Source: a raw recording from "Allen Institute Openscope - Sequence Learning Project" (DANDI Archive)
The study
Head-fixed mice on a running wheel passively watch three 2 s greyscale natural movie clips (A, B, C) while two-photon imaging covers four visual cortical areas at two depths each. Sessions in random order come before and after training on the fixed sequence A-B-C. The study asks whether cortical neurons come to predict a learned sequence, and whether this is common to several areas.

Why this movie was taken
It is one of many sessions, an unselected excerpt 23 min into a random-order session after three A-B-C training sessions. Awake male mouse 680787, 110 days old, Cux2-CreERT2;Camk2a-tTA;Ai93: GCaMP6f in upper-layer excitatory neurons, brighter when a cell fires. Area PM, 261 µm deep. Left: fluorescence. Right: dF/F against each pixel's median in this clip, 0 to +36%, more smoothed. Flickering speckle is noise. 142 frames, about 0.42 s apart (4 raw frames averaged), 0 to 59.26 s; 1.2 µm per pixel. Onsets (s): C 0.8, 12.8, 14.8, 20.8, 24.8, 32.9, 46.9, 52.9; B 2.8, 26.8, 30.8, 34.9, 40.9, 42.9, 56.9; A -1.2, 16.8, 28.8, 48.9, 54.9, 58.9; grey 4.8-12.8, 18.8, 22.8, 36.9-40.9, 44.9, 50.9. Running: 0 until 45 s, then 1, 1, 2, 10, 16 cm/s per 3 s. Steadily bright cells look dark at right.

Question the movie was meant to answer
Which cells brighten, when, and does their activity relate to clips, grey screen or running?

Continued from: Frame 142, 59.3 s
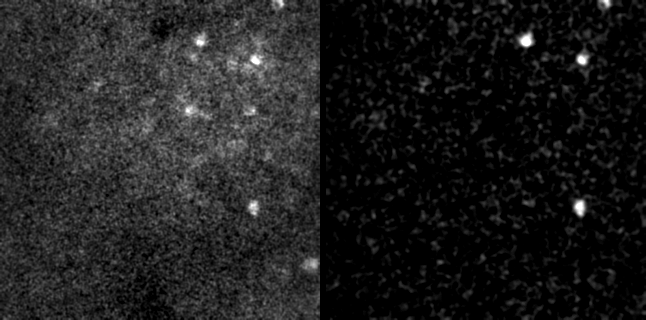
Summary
Upper-layer pyramidal neurons in PM combine visual, recurrent and running-related input. When they spike, calcium enters and GCaMP6f reports it with a delay, fading over a fraction of a second to about a second. In this movie firing was sparse and passed among a few cells. One neuron was active at 0.0 s during A, and a central cell surged at 1.7, 21.9 and 34.0 s, each time in C. A close pair of spots, probably two touching somata, brightened in six of seven B clips, most clearly at 36.1 and 43.3 s. Firing continued without clips or running in grey, notably at 6.3–10.9 s and 40.3–40.8 s, so it was probably spontaneous. One neuron burst at 16.4 s, late in C, as it had at 2.9 s. An edge neuron was strong at 25.6–26.9 s, and a different edge neuron stayed high from 43.3 s through B, grey and C. Walking began after 45 s. During fast running four neurons were active together by 59.3 s, but most cells stayed quiet.

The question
The movie answers this partly. The best clip-related response is the close pair: it rose at 3.4, 27.3, 31.5, 36.1 and 43.3 s, 0.4–1.2 s into B, with a faint rise at 42.5 s in a sixth B, and in no A, C or grey period. The match stays unlikely by chance after allowing for having searched about fifty cells and three clips (about 0.002 for the five clear rises), though a less selective rank-based test does not reach significance. The central cell surged about 1 s into only three of eight C clips, which chance among many cells could give. Bursts under grey show that grey does not silence cells; whether grey drives any is unclear. Slow walking changed little. At 10–16 cm/s bright somata rose from about one to about two per frame, three in the last seconds, and the diffuse signal peaked at 58.0 s, but there was no population-wide surge. In other work, running often goes with lower activity in PM during visual stimuli (PMC8967903). One bout, confounded with clips, cannot settle it here. Learned prediction is not testable here. Apparent silence is also a limit of the method: in this mouse line, wide-field-of-view imaging detected only about a quarter of two-spike events (PMC8060029).

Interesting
First, the close pair's B responses followed C, A, grey and B itself, so B content rather than the trained A-B transition probably drives it. Its timing within B varied, and it failed in the last B, when the mouse ran. Confidence is moderate, because the signals are weak and the clip is short. Many B repeats at rest and while running, with time-shuffled controls, would test this.

Second, the bright edge neuron's calcium took about five seconds to fall (46.7–51.7 s), longer than GCaMP6f decay. Recurrent input may sustain its spiking. Confidence is moderate; slow clearance could contribute. Targeted electrical recording with imaging would test it.

Third, the same upper-cluster and lower neurons were active near the B-to-A switch at 28.6 s and again at 57.6–59.3 s. They could share input. Confidence is low: there are two episodes, the lower cell also fired in grey without its partner, and the vessel-side cell joined only the second. Cell-matched correlations across many grey periods and clips would test this, followed by holographic stimulation of one member.

